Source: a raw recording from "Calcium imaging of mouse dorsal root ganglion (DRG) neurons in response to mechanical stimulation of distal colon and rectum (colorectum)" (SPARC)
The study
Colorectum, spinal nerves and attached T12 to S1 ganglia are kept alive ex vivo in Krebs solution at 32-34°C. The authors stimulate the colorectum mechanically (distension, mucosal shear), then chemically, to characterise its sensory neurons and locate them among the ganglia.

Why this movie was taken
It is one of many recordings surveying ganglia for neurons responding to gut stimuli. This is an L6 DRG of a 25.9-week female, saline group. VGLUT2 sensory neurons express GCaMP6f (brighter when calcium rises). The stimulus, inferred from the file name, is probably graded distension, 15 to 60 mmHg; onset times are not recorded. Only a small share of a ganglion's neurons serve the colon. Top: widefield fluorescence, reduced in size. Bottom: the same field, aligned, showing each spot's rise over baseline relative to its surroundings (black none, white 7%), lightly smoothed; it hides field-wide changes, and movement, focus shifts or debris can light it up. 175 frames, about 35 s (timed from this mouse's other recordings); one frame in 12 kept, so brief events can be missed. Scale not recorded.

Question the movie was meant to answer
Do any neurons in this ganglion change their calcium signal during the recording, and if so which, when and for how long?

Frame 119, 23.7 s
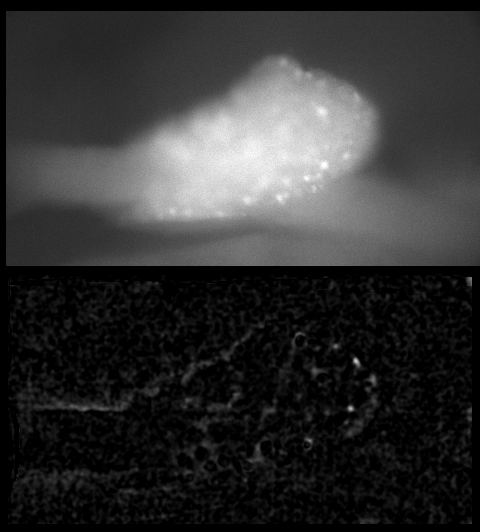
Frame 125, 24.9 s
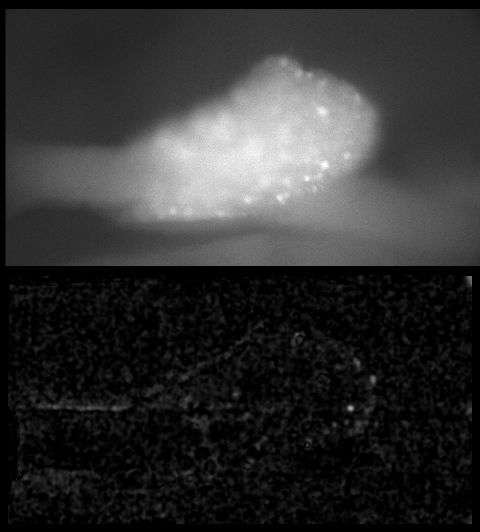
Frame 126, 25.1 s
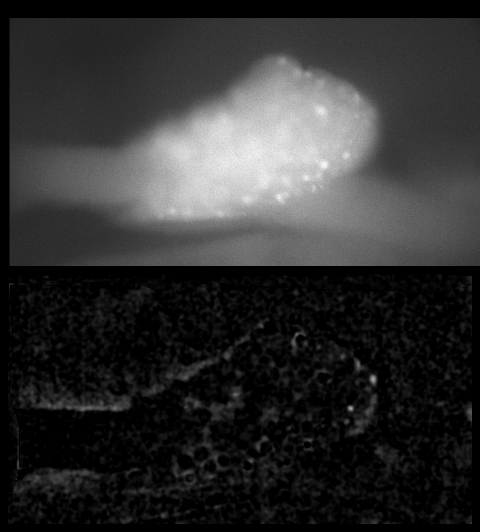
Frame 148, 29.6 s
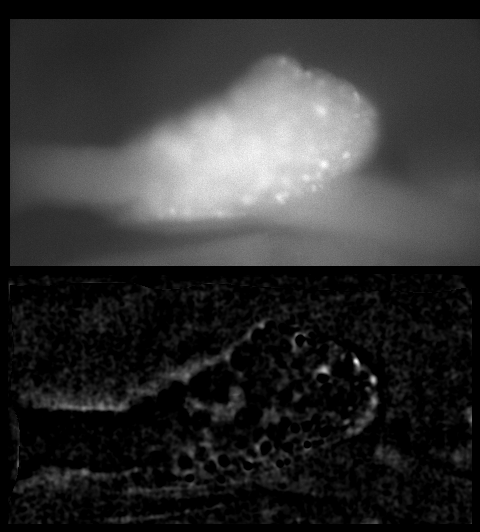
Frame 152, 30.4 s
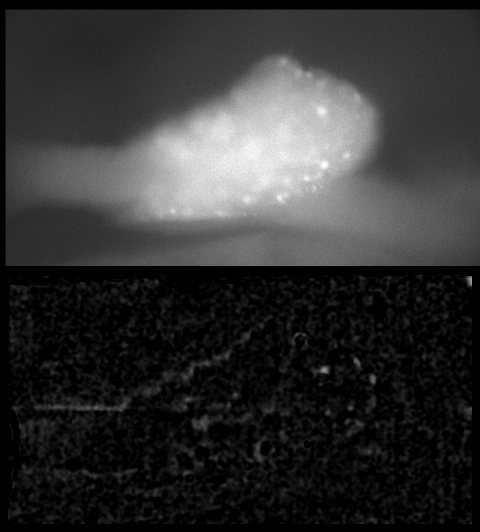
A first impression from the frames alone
Three neurons change state within about 1 s, roughly 2 s into the last hold, while the tissue looks still. Seen and measured in the notes: the inner neuron fades from 26.6 s and is nearly gone by 27.4 s, the cap strengthens from about 27 s, and the rim neuron jumps from about 12 to 19% by 27.6 s. The trunk border and the rings around deeper cells look almost the same at 25.9, 27.0 and 28.0 s. Established: DRG cell bodies normally receive no synapses, so near-synchronous changes of opposite sign need a shared peripheral cause or an optical one. Inference: a colon contraction or wall relaxation during the hold could load some endings and unload others. In-series and in-parallel receptors would give opposite signs. Coincidence among three cells, or a tiny local refocus, remains possible. The notes treat the events separately and do not ask whether they are one event.

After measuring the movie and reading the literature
Three gut-sensing neurons change during one steady distension
About 1 to 2 seconds into the last, probably strongest, stretch of the gut, two sensory neurons brightened and one dimmed while the tissue was still, but nothing shows that the three changes were one event rather than neurons separately starting or easing off.

What cannot be tested comes first. There is no colon video or pressure trace, one frame in 12 was kept, and all three neurons are clearly visible in only one recording. The cause is therefore inferred.

The change itself is seen. Tissue shifts begin at frames 29, 61-62, 94 and 126, matching the authors' four 5-s pressure steps, so the event lies in the last hold, probably 60 mmHg. Within it 3 of 3 named cells change: rim and cap brighten, inner dims. At the two higher thresholds no other cell-sized spot in the scanned ganglion does so, and a null comparison gives at most one spot. Position and sharpness show no step, while static bright cells, which respond to real movement, stay level. The processed lower panel is smoothed in time and could blur onsets, but these tests use the upper panel frame by frame, with spatial smoothing only. Averaging four or five frames was used for the maps, not the onsets. Sampling of 0.2 s could hide brief spikes and shift onsets by a frame, but could not create a sustained change.

The first reader's single event is not supported. Inner and cap start about 1.2 s after the step and rim at 2.0 s. Separate onsets fit better than a common one (0 of 150 bootstrap runs). The spread is nevertheless only 0.8 s, so the stated refutation was not met, and one cause with different delays remains possible. Three random times would lie this close in about 12% of cases, before allowing for choosing the triple afterwards.

The triple repeats in 0 of 3 other recordings of this ganglion, weak evidence for rim and inner, which are poorly visible there. Cap brightens late in Lyr2 but declines in Lyr4, where it was recruited earlier; its sign seems to depend on history, not on a fixed receptor arrangement. In the third hold rim and inner covary positively (r 0.64, outside the null), contrary to opposite loading but possibly hinting at shared drive; it is one of six comparisons.

I favour separate recruitment and adaptation, about 65%. Against this, rim is prompt in 3 of 4 holds and 2 s late in the last, and inner and cap begin together with opposite sign. A wall contraction, creep or delayed pressure remains at 25-30%; the listed Krebs recipe contains no nifedipine.

The nearest opened work, PMC6513768, already shows graded recruitment of colorectal neurons, and PMC7991386 uses this protocol. What remains is a single descriptive instance, three cells in one hold.

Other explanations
1. Shared cause in the gut wall (contraction, creep or delayed pressure rise), about 25-30%. SEEN for: rim late in 1 of 4 holds; inner and cap start together. The recipe listed in the source has no nifedipine, so contraction is possible. SEEN against: no repeat in 0 of 3 same-ganglion recordings (limited by focus); no displacement at that moment, though whether a contraction would move the ganglion is untested; common onset rejected; pair signs unstable: in the third hold plateau rim-inner r +0.64 (null 95% -0.45 to 0.49), cap-inner -0.32 inside null, and after frame 139 rim-inner +0.36, cap-inner -0.47, rim-cap +0.23, all inside null. The +0.64 is one of six comparisons. It speaks against opposite sign but also for some shared drive between rim and inner.
2. Local refocus or movement, about 3%: static bright cells do not change at the event, yet change strongly at real steps.
3. Display artefact, about 2%: the effect is in the upper panel without temporal smoothing.
4. Coupling within the ganglion, about 2%: distance and opposite signs make it unlikely (inference).

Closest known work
Nearest opened: PMC6513768 (passages), same laboratory, 791 afferents, 5-s steps of graded distension with GCaMP6f, threshold classes. Same: stimulus, indicator, recruitment by pressure. Differs: its listed solution contains nifedipine; passages read give no timing between cells within a hold.
PMC7991386 (opened): same preparation and protocol, per-cell classes; no coordinated change found.
PMC3791392 (passages): maintained stretch gives synchronous calcium transients across varicosities of one rectal axon, with nifedipine and hexamethonium. Differs: within one axon, not between neurons.
PMC7954293 (abstract only): periodic colonic contractions raise pressure in mice; no neuron recordings.
PMC9916822 (abstract only): dye coupling of DRG neurons with neighbouring cells' glia; a lead only.
Left as new: one descriptive instance, 3 cells in 1 hold, of staggered opposite-sign changes; no new mechanism.

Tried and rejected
Focus or motion step at 132-138: none. Artefact of the processed panel: upper-panel traces agree. Event detector at z 6.5: too permissive, many small changes in every hold, so not used for rates. Step-time clustering across holds: not used, because pure noisy ramps give 2.4 s (IQR 2.0-3.0) with that estimator. One shared onset: rejected. Repeat in Lyr2-4: not found. S1 and L5: no comparison of the same cells possible. Literature searches: no direct match for contraction-linked between-neuron changes in the ganglion. Not runnable: full frame rate, since 1 frame in 12 was kept; pressure or colon video; nifedipine.

